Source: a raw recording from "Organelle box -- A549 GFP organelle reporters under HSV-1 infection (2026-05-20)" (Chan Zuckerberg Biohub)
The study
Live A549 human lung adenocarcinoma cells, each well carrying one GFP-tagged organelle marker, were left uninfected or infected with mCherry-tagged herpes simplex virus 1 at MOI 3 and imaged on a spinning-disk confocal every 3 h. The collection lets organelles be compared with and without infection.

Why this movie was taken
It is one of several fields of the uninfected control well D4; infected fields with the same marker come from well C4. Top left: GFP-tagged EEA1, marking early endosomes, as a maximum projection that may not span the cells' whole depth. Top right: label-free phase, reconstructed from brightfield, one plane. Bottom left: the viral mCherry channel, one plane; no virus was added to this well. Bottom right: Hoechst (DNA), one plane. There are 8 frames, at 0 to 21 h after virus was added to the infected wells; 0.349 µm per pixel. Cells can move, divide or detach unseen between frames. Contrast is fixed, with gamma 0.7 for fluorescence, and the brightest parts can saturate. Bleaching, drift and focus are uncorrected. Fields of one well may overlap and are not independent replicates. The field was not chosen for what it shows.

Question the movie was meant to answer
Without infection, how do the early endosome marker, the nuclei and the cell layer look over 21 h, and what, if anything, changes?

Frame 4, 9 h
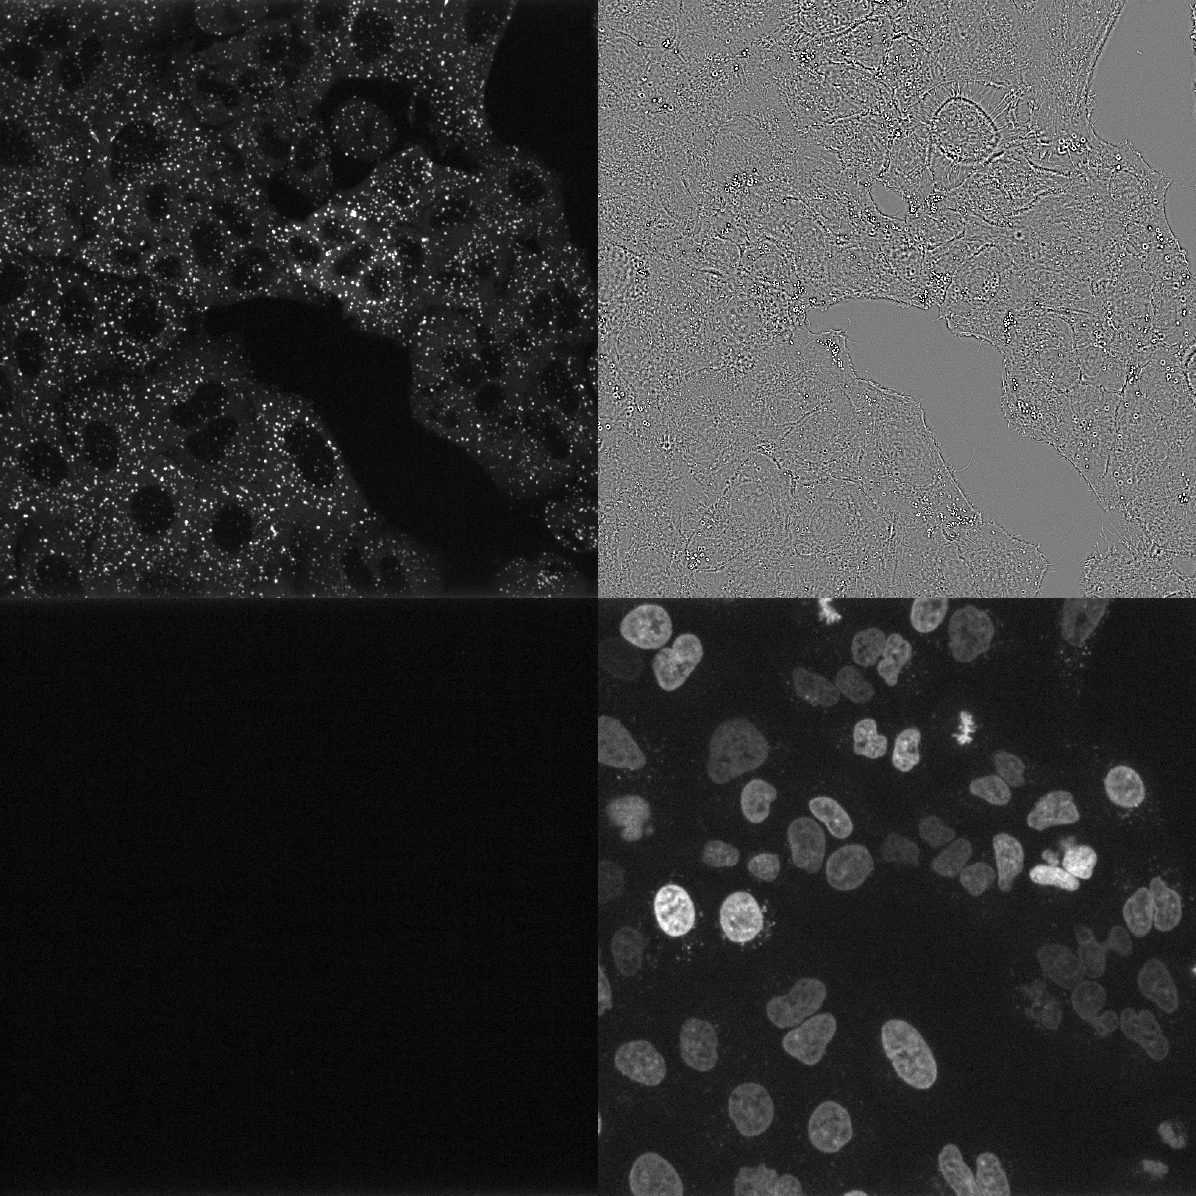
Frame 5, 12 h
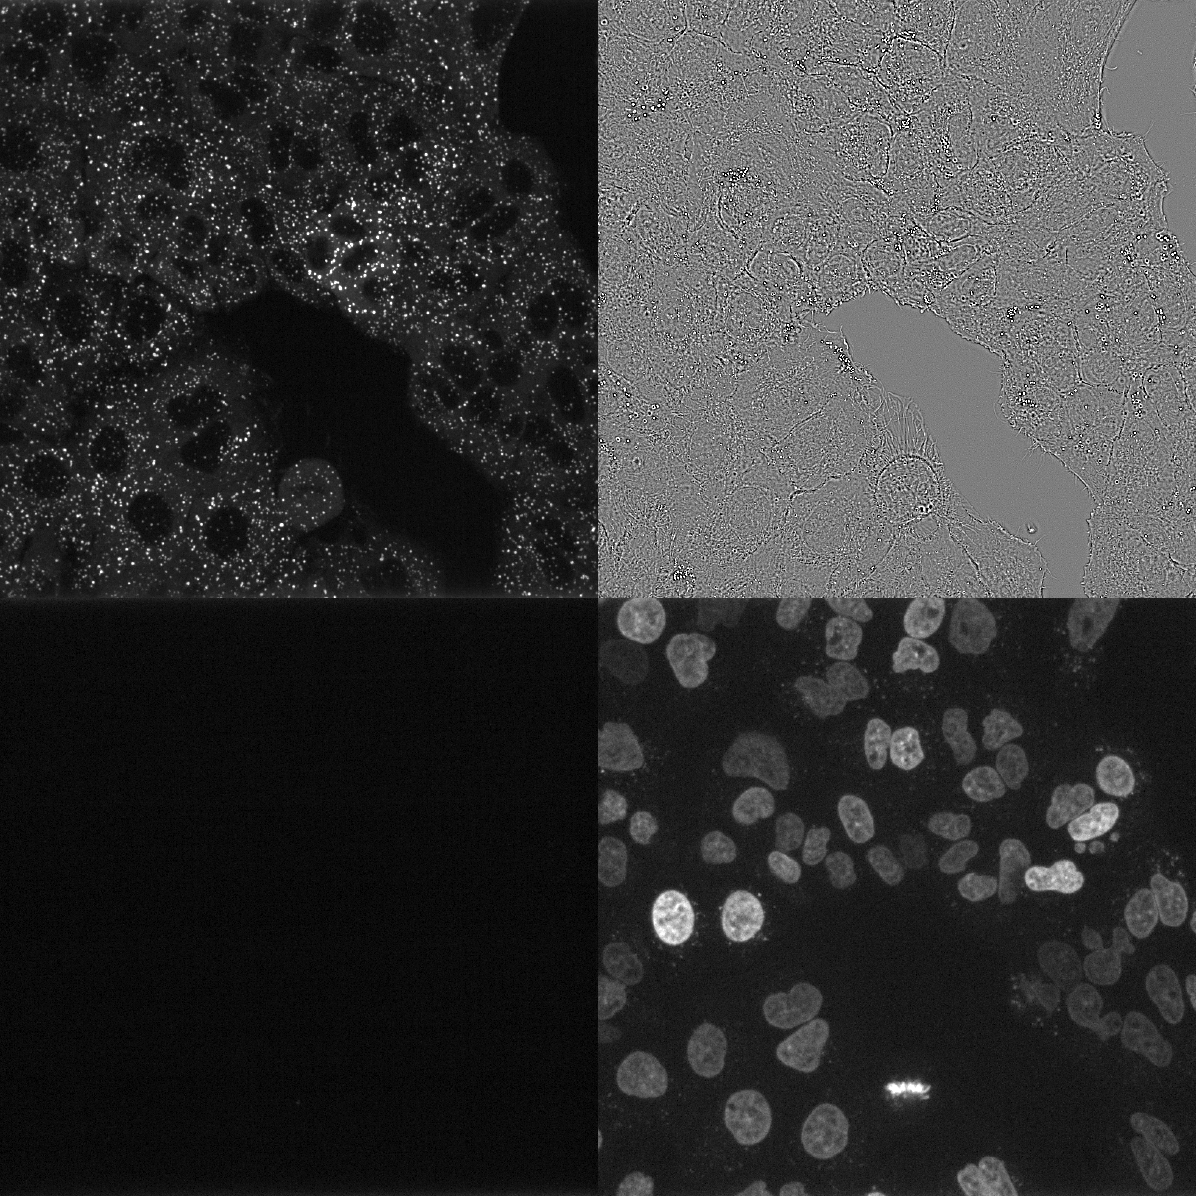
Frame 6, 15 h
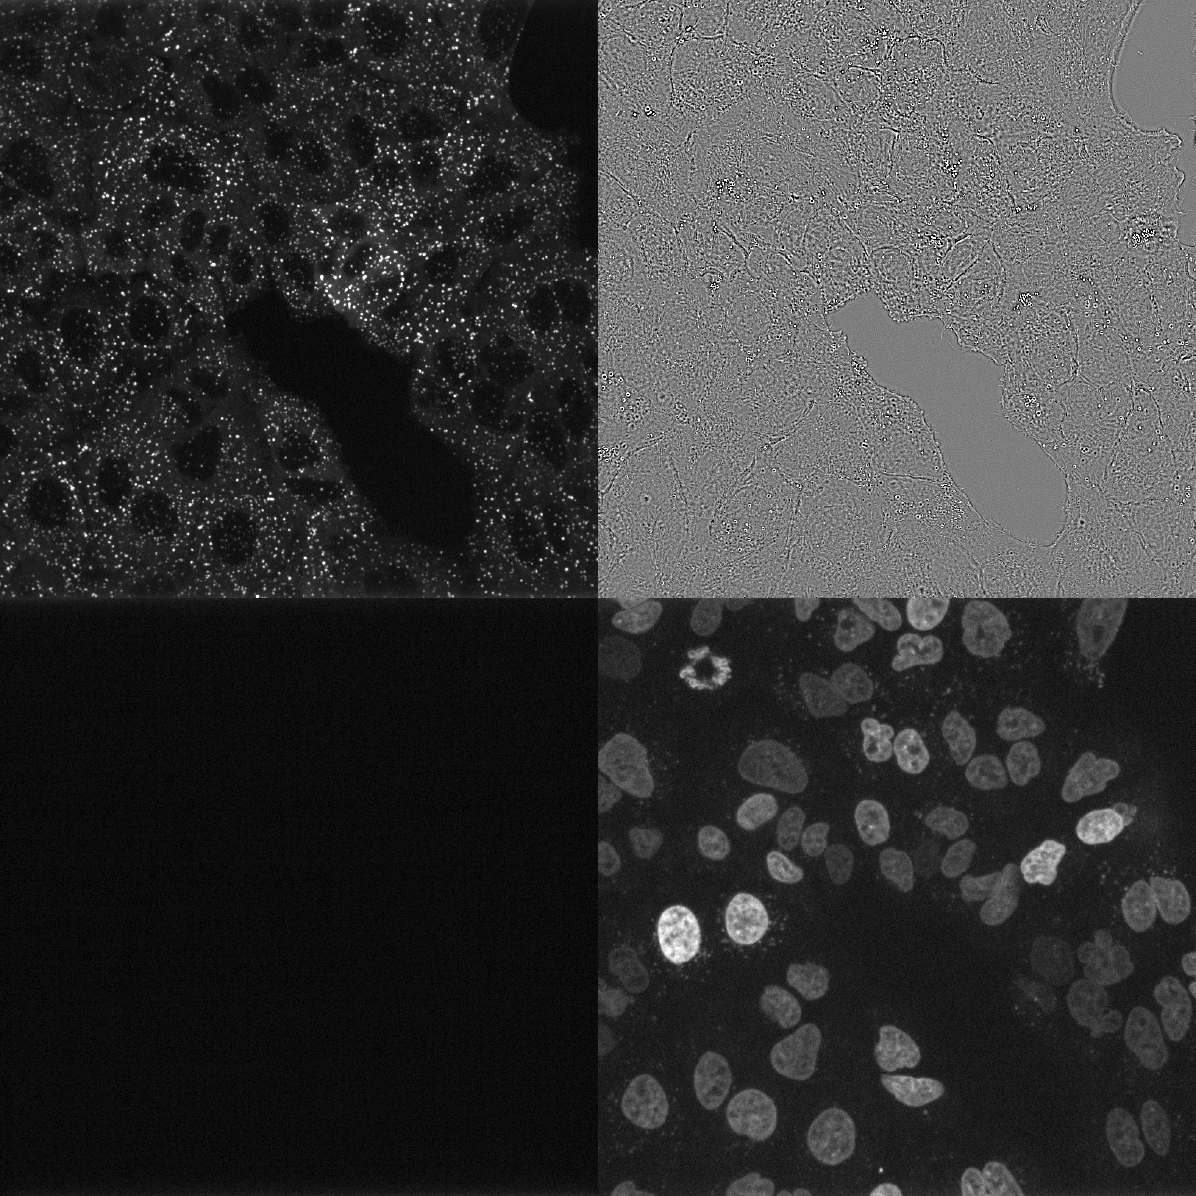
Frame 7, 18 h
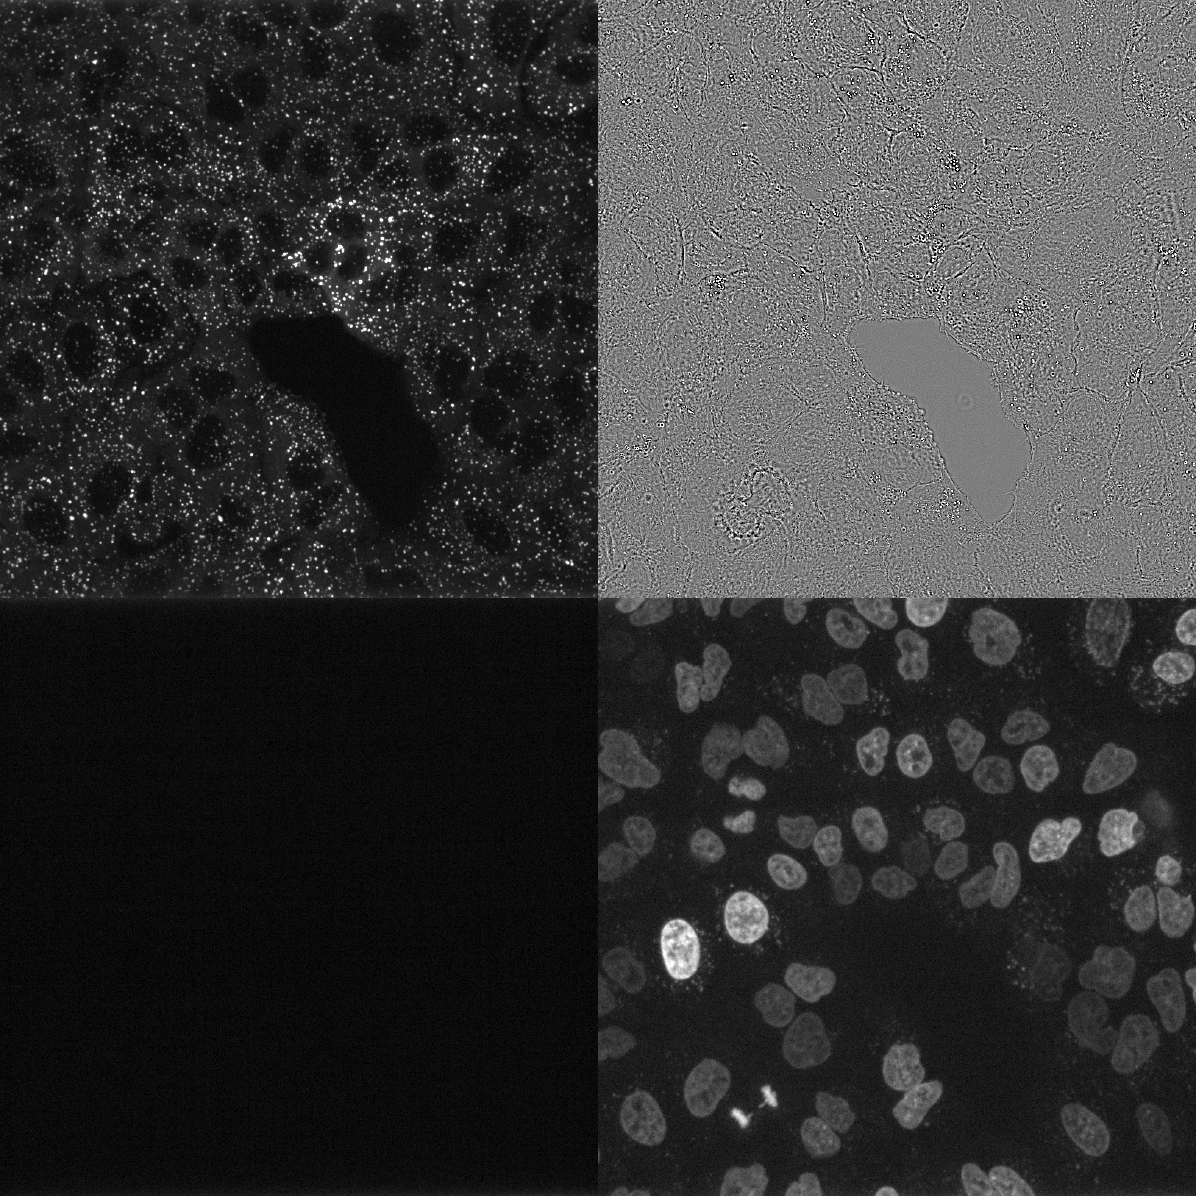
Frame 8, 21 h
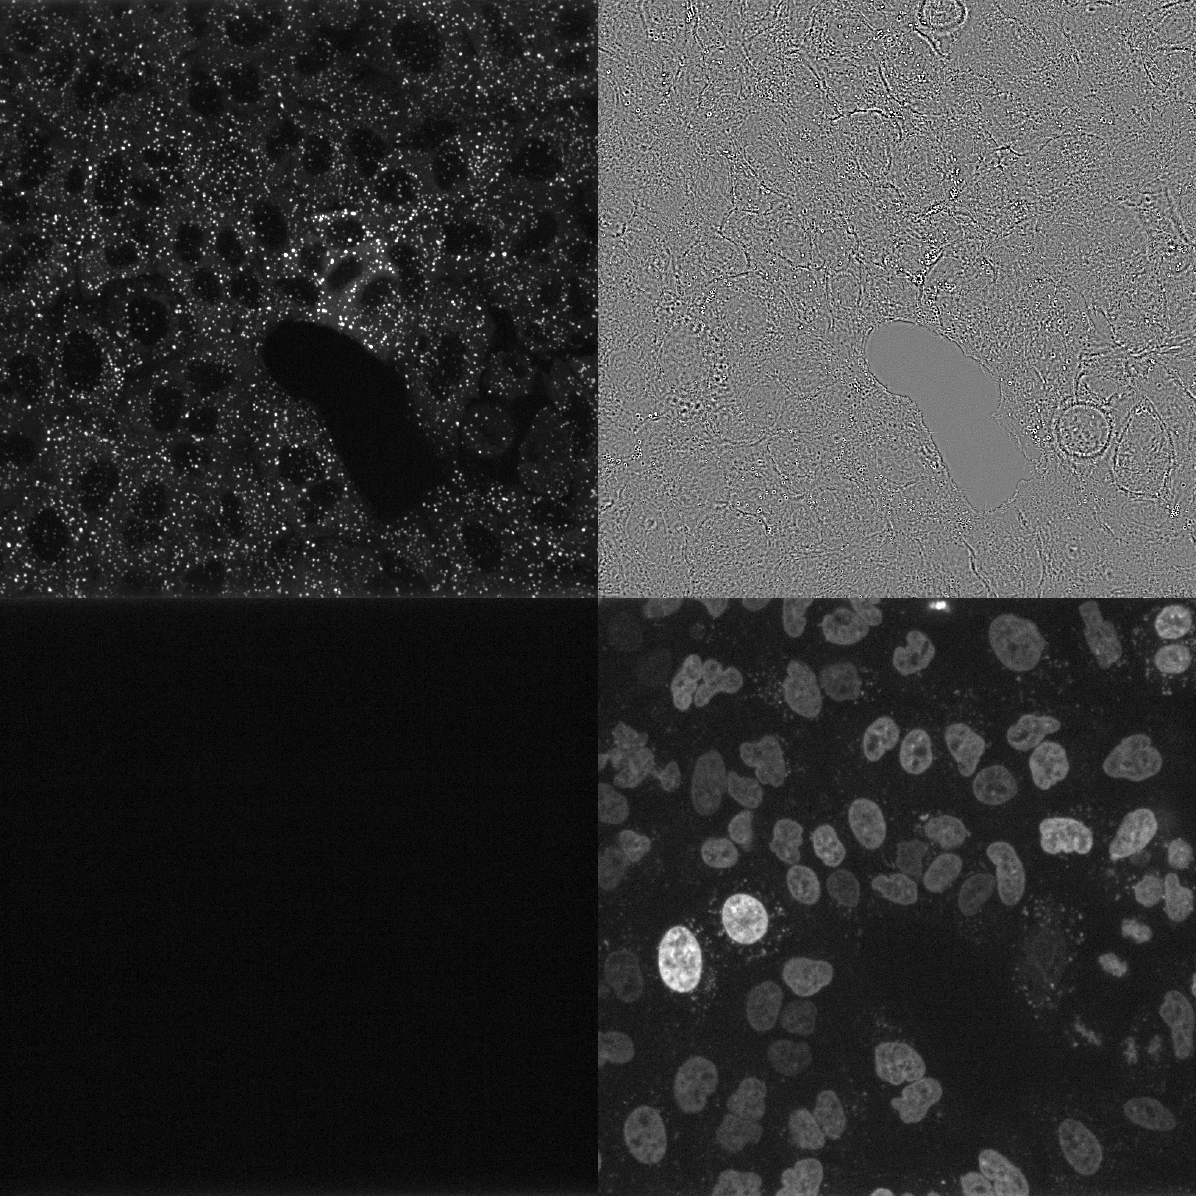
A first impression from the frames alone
Some cells carry a halo of small extranuclear Hoechst puncta, clearest late around an unusually dim nucleus. Seen: fine dots surround certain nuclei. A few lie beside the bright left nuclei from the first frames. A denser halo surrounds the faint gap-edge nucleus at 18-21 h. Most neighbours show few. The notes never explain these dots. Known: Hoechst can label mitochondrial nucleoids, cytoplasmic chromatin fragments and surface or mycoplasma DNA, and it can accumulate in acidic vesicles. Inference: EEA1-GFP bleed-through is a poor explanation, because the bridge cells with the brightest EEA1 show no matching Hoechst halo. The restriction to particular cells suggests a cell state, such as lysosomal dye loading, stress or enlarged nucleoids. It matters for the study because extranuclear DNA-like puncta in uninfected cells could be mistaken for an infection effect.

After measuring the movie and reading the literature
DNA-dye specks outside nuclei look like granules
In uninfected lung cancer cells, the blue DNA channel shows small real specks outside some nuclei; they lie on grainy parts of the cell and glow very faintly red, which fits lysosome-like or fatty granules better than loose DNA, though no marker test was possible.

The tests that would name these specks (a lysosome, mitochondrial or DNA marker, unstained cells, mycoplasma PCR) cannot be run on these movies. What follows separates what is seen from what is inferred.

Seen. Some uninfected A549 cells carry fine spots outside the nucleus in the Hoechst channel. In the main movie they outnumber equally deep negative spots 140 to 7 at 0 h and 223 to 9 at 21 h, and none falls in the cell-free gap. They are unevenly shared: the top fifth of nuclei hold 58-59%, and 13 of 47 and 26 of 78 nuclei have none. They appear in 5 of 5 other movies' early frames, from two wells. Hoechst and phase are single planes, so projection cannot make them; the EEA1 projection affects only the EEA1 comparison. Resizing may widen spots, and focus may alter counts.

The first reading needs two corrections. The spots are present from 0 h; the rise per nucleus is seen in 4 of 4 control fields with a fixed threshold but 1 of 4 with a noise-scaled one. And they do not mark dim nuclei: no correlation in 8 of 8 control field-frames. At the gap edge a smaller group sits beside a lobed neighbour from 9 h, and outlines overlap at 18 h, so that halo's owner is uncertain. The reader was right to reject EEA1 bleed-through.

Inferred, about 65%: lysosome-like or lipid granules, lit by dye or by autofluorescence. Compared with the same distance from the same nucleus, puncta sit on grainier phase texture in 4 of 4 control fields and 51 of 58 nucleus-frames. One D4_2 cell shows its puncta following a granule cluster in all 8 frames. Puncta also glow faintly red in 27 of 31 control frames, 4 to 9 times more than equally contrasted DNA spots inside nuclei. DNA-bound dye alone should not differ like this.

Against: red is only about 1% of blue and appears in 2 of 4 early infected-well frames, with few puncta. Slight crosstalk exists, 7 of 58 nucleus-frames lack the phase match, and per-cell granularity predicts puncta in only 2 of 12 field-frames. Mitochondria also look grainy, and acid dims Hoechst. Nucleoids, host DNA and mycoplasma stay possible.

Nearest work is a mycoplasma study showing non-mycoplasmal Hoechst spots as false positives. New here is only the A549 pattern with its phase and red features. In two infected fields spots fall to 0.19-0.33 per nucleus by 21 h as nuclei dim, cause untested. This is mainly a caution for measuring extranuclear Hoechst.

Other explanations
1. Mitochondrial nucleoids, 13%. For: perinuclear; phase match does not exclude mitochondria; HSV-1 is known to deplete mtDNA and puncta fall in 2 of 2 infected fields. Against: several hundred nucleoids per human cell while most cells here show 0-10 spots; about 1 um wide; red component in 27 of 31 D4 frames. Many faint nucleoids could be missed.
2. Host cytoplasmic DNA, 8%. Known with LC3/LAMP1 in aged fibroblasts (PMC6413746); DNA inside lysosomes would satisfy both readings. Against: red component. No DNA-damage test.
3. Mycoplasma, 6%. For: extranuclear Hoechst dots are its classic sign (PMC12270630). Against: perinuclear and clustered, none in the D4_4 gap, 13 of 47 nuclei with none. Not excludable without PCR.
4. EEA1-GFP bleed-through, <3%. Hoechst at bright EEA1 spots is -0.13 to 0.35 in 8 D4 field-frames, against 21-29 for puncta. It slightly exceeds the shifted level (e.g. D4_2 0.35 v -0.06 +/- 0.16), so a trace cannot be excluded, but it cannot make the puncta. Per-cell EEA1 level correlates with puncta in 6 of 12 field-frames but 0 of 3 in the main movie.
5. Noise or compression, <1%.
6. Focus: cannot create the cell-to-cell pattern but may produce the late rise and dim gap-edge nucleus (about 50%).

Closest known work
NEAREST: PMC12270630 (opened): Hoechst spots outside nuclei that persist after mycoplasma removal, attributed to cytoplasmic DNA. Same: appearance and the warning about false positives. Differs: MDA-MB-231/B16, no time course, no phase or spectral comparison. Left as new here: the pattern in A549 control cells, its phase match and weak red component.
PMC7674423 (opened): Hoechst brightens in lipid, dims in acid; bacteria and liposomes, mechanism only.
PMC6413746 (opened): extranuclear DNA with LC3/LAMP1 in old fibroblasts, by DNA immunostaining.
PMC13585023 (opened, a check, preprint): HSV-1 causes mtDNA/TFAM loss; relevant only to the infected fields.
PMC5595809 (opened): live nucleoid imaging with SYBR Green I in HeLa.
PMC3840660 (opened): LysoTracker in mouse AT2 lamellar bodies.
PMC11468280 (opened by keyword): long live imaging with Hoechst; no text on lysosomes, vesicles or puncta found.
PMC6952905 (opened): mycoplasma and mtDNA labelling.
PMC5097359 (opened): ABC-transporter dye efflux; no vesicle result in passages read.
PMC12566903 (abstract only): lysosomal ABC-transporter sequestration still debated.

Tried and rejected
Link to dim nuclei: rejected in 8 of 8 D4 field-frames; C4_4 at 0 h shows the opposite. Link to GFP level per cell: inconsistent, 6 of 12 field-frames, 0 of 3 in the main movie. General late onset: rejected as stated, since puncta exist at 0 h in 6 of 6 movies including this one; a per-nucleus rise depends on threshold, 4 of 4 v 1 of 4. Automatic gap-edge halo count: discarded. Hoechst crosstalk as sole cause of the red signal: rejected in D4, since matched nuclear spots show 0.06-0.12 against 0.25-0.49; but that control is itself 2.3 to 4.3 SE above zero, so slight crosstalk exists. Bright nuclei exceed surroundings in red in 1 of 4 fields (D4_3 13.67 v 12.50). Phase match as mere nearness to the nucleus: rejected by the distance-matched control. Standard errors treat recurring puncta as independent, so they are optimistic. Nuclear masks differ between calls, and per-nucleus values are approximate.

